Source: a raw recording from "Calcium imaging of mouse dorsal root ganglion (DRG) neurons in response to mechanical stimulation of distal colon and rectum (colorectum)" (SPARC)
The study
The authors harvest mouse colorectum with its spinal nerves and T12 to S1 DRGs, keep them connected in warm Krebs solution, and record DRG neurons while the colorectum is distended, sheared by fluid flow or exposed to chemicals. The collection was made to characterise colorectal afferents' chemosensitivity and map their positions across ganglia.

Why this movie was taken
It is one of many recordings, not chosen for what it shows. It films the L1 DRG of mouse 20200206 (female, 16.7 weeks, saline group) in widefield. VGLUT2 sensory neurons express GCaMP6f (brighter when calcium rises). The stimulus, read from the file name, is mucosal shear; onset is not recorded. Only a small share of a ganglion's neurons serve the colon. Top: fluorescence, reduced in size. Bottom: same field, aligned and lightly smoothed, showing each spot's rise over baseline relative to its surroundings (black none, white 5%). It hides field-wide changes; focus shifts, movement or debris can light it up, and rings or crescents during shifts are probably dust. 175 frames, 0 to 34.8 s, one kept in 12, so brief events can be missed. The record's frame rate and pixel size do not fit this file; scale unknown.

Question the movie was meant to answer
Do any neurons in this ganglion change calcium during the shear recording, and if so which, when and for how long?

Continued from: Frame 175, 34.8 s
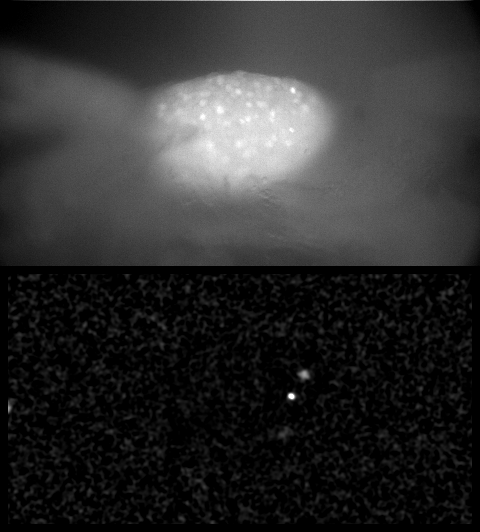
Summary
DRG somata report peripheral activity: spikes arriving from an axon open calcium channels, and GCaMP6f brightens until calcium is cleared. In this L1 ganglion one VGLUT2 neuron responds strongly and at least two others weakly. A cell near the brightest soma makes small transients at 1 to 3 s, while the tissue is still. From 6.2 s the ganglion is jerked repeatedly toward its free edge, mostly every 1.2 to 2 s, with a last large jerk at 24.4 s and a weak one at 27.0 s. During this time the smaller soma of a mid-ganglion pair gains one to two percent, near 9.8 s and on and off between jerks from 12.8 to 18.6 s. The jerks dim that cell, so they do not explain its rises.

The small responder then changes clearly. It starts at about 21.2 s, jumps to about 10% by 23.6 s, reaches 14% by 25.4 s and declines slowly to about 12.5% at the end. After the jerks stop, the cell near the brightest soma rises again from 28.0 s to nearly 4%, the mid-ganglion soma dips at 26 to 27 s, peaks near 2.5% at 30.4 s and recovers, and a doubtful deep source toward the lower border rises at 26.4 to 27.2 s and again from 31.2 s.

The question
Partly answered. One VGLUT2 neuron, in the half of the ganglion away from the tapering band, clearly raises calcium from about 21.2 s to the last frame, at least 13.6 s; its full duration is unknown. The 15.4 s frame lacks its signal; at 24.0 and 34.8 s it is strong, with a soma distinct in the raw fluorescence. The cell near the brightest soma is active at about 1 to 3.5 s and from 28.0 s to the end. The mid-ganglion soma changes on and off from about 9.6 s and is back at baseline by 34.4 s. The source toward the lower border is doubtful. No shear onset is recorded, so neither shear sensitivity nor colonic origin is established, and the file's uncertain frame rate makes all durations provisional.

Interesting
1. The strong responder climbs in steps and decays little in 10 s. It is silent in three other recordings of this ganglion, two during probable distension and one during shear at another depth. Mouse colorectal mucosal afferents ignore distension, are mostly silent at rest and usually fire a brief burst to stroking (PMC6288476), so silence at rest and during distension fits that class but so long a response does not fit easily, unless flow continued. Injury discharge or store release could also do it. I am confident of the rise, not its cause. Repeated, timed shear with unclipped traces, then tetrodotoxin, would test it.

2. The cell near the brightest soma is active on and off in all four recordings, so it is probably spontaneously active or driven by something common to them. The mid-ganglion soma also changes by several percent during distension. Confidence is good that both are real cells, low that either reports shear. Long unstimulated recordings and retrograde colonic labelling would separate these.

3. The strong rise begins late in the series of jerks, and the clearest overlap of active cells follows their end. The jerks could be gut contractions, flow or handling; steady perfusion alone is unlikely, since another shear recording of this ganglion barely moves. Tugging might itself excite axons. Confidence is high for the movement, low for any link; exact timing is limited by keeping one frame in 12. All frames, with luminal pressure recorded or the gut relaxed with nifedipine, would test it.

